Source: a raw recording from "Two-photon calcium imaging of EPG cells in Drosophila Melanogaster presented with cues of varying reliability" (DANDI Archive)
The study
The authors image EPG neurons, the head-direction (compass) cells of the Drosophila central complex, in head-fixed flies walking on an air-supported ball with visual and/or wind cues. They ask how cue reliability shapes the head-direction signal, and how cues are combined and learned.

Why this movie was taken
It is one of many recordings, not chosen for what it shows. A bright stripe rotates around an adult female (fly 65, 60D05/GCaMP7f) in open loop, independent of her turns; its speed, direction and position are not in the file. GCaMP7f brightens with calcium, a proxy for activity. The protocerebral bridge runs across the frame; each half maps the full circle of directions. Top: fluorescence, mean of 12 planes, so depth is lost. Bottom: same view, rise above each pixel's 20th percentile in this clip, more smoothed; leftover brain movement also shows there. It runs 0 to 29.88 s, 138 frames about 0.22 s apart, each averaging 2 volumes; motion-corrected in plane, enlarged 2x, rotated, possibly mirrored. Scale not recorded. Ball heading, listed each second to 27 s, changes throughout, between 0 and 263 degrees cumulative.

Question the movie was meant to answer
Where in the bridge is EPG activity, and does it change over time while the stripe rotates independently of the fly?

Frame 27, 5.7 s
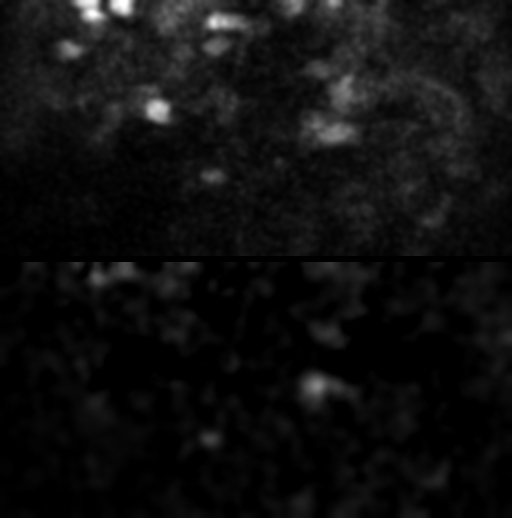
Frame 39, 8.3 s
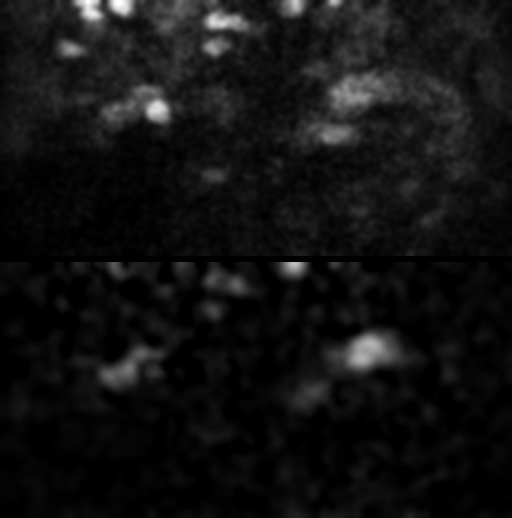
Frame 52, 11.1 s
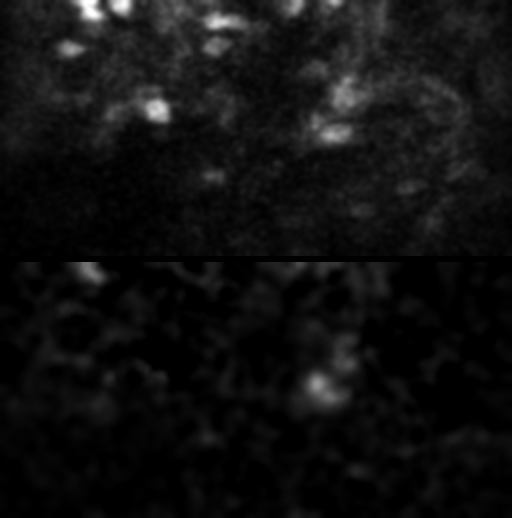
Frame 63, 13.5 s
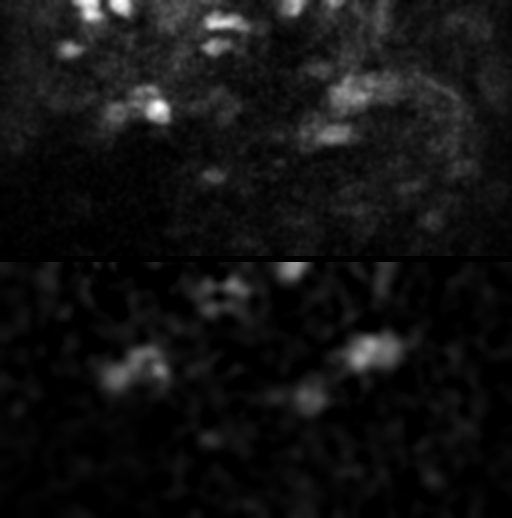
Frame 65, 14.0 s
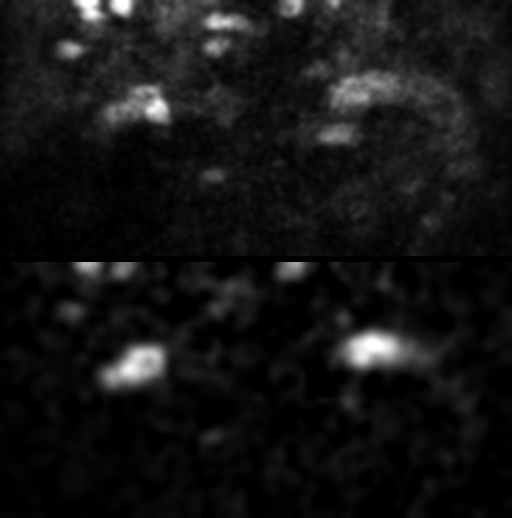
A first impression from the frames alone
EPG bump swings between two neighbouring headings about every 5.9 s for five cycles. Frames: EPG terminals at the midline end take over near 5, 11, 17, 23 and 28.6 s. Between visits the arch and the opposite strip light up together. Established: turning input and visual landmark input can both move the bump. Inference: such regularity suits a periodic drive, probably the rotating stripe. If so, the bump is being pulled over only part of its circle rather than carried fully round, which would be a partial capture of the compass by an unreliable cue. Rhythmic turning is the main alternative, because ball heading has a similar rhythm after slow drift is removed. That correlation is weak evidence, since another fly's heading matches this bump about as well in magnitude.

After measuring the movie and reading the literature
Fly compass swings in time with circling stripe
While a bright stripe circled a walking fly, activity in her brain compass swung back and forth between two directions about every 5.8 seconds, with no sign in the visible part of going all the way round.

Two things cannot be tested here: there is no stripe log and no darkness clip. The cause below is therefore inferred.

Seen: in fly 65 the compass bump leaves the arch and its partner strip for the midline end of the bridge at 4.8, 10.7, 16.4, 22.9 and 27.9 s, and returns in between. The period is 5.7 to 5.9 s. Arch and strip rise together (r = 0.95) and oppose the midline end (r = -0.77), as one heading written twice across the bridge should.

Pace: the Methods list stripe speeds including 60 and 180 degrees per second, nominally 6.0 and 2.0 s per turn. Fly 30 has 5.70 s, fly 68 has 1.90 s, and fly 65 has 1.90 s in another clip, and marginally in a third. So 4 of 4 other stripe clips carry one of two rhythms, and the one wind-only clip carries neither. The stripe is the simplest pacemaker. Both periods are 5% short of nominal, which I cannot explain.

Swing or full turn: in main, phases form two blocks, and 3 of 4 cycle steps close on themselves. Against this, the outer glomeruli are dim and the two stations lie near half a circle apart, so a quick hidden pass remains possible at about 30%. Where labelling is good, the count is clear. Fly 30 makes about 0 turns in each of two cycles, then about 1 in each of three. Fly 68 makes none in 3.8 cycles while hardly turning.

Turning: the fly's heading correlates with the bump after the common rhythm is removed (r about 0.6, p 0.002-0.003; 0.47, p 0.02 at 5.7 s). But the match of turn direction at 7 of 8 transitions is no better than shifted times give (p = 0.12), and the lag-corrected correlation has p = 0.08. Turning alone fails at 8.3 s, when the bump returns with heading almost still, and does not explain fly 68. In fly 30, however, the swings follow her turns closely (r = -0.80), so self-motion may explain those two cycles.

Could processing do it? Averaging 12 planes hides depth and could hide dim glomeruli, which bears on swing versus full turn. Averaging two volumes gives 0.22 s frames, much shorter than either period. The per-pixel baseline is constant in time. The clips are the first 30 s of each recording, so stripe onset may matter, and later behaviour is unseen.

The source plots this protocol in Extended Data Fig. 7, unseen. The nearest opened work is a model in which the bump oscillates between a fast cue and self-motion (PMC11365315). What is left is the measured swing and one fly's change from swinging to full turns: a new case of a known kind.

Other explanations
1. Turning alone drives the bump (about 15%). FOR: detrended heading against swing r = 0.74 (p = 0.08 over lags); with the rhythm removed from both, r = 0.59-0.63 (p 0.002-0.003), 0.47 (p 0.02) at 5.7 s, other flies at most 0.38. In fly 30 the swings go with turning (velocity r = -0.80), less so once she rotates (-0.36), so her two swings may be self-motion tracking and not partial capture. AGAINST: the bump returns at 8.3 s with heading 149, 158, 156 deg; heading drifts about 200 deg by 12 s without moving the two stations; fly 68 swings almost without turning. The turn-sign match, 7 of 8 transitions, is NOT significant against shifted times (p = 0.12), and fly 30's heading matches 8 of 8 with opposite sign. So it is no evidence by itself. Fly 30 is not an independent null for the first reader's comparison either: nearly the same bump period, heading fitted by 6 s with R2 0.75.
2. Full rotation with an invisible part (about 30%). FOR: dim outer glomeruli. AGAINST: they brighten more in the same fly's other clips, and arch phases do not progress.
3. Movement, focus, bleaching or processing (under 3%): neighbouring regions change in opposite directions, and the period differs between clips handled the same way.
4. Intrinsic rhythm (under 5%): the period differs between clips of one fly.

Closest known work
Nearest opened: PMC11365315 (passages), a ring-attractor model in which a cue moving too fast relative to the self-motion signal is not followed closely and the bump 'oscillates between the two signals' (Fig. 12C). Same: incomplete tracking and switching. Differs: simulation, cue and self-motion coupled by a gain, millisecond time scale. Left as new: a measured swing in fly compass neurons, and fly 30's change from 0 to 1 turn per cycle.
PMC12321575 (source, opened): same data; visual shifts followed to different degrees; swing not described in the passages read.
PMC5440168 (opened, no match for open-loop or rotating): turning moves the bump.
PMC10175609 (abstract only): optic flow in locust compass cells.
PMC4704792, PMC7753972, PMC6320684 and PMC8115876 are not in the open collection, so an earlier report there cannot be excluded.

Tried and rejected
Turn-sign match 7 of 8: dropped as evidence, p = 0.12. Heading correlation over lags: p = 0.08. Sine phases as a swing-versus-rotation test in flies 30 and 68: not discriminating, replaced by turns per cycle. Population-vector angle in the same fly's two 1.9 s clips: net turns vary with settings, even in sign, so not used. 5.7 s in main: slightly worse fit. A 1.9 s component in main: none (p = 0.46), so it is not a fixed scanner artefact. Soma ROIs carry a weaker rhythm and may be EPG bodies, so not a control. The wind clip's slower best period (10.7-13 s) was not pursued.

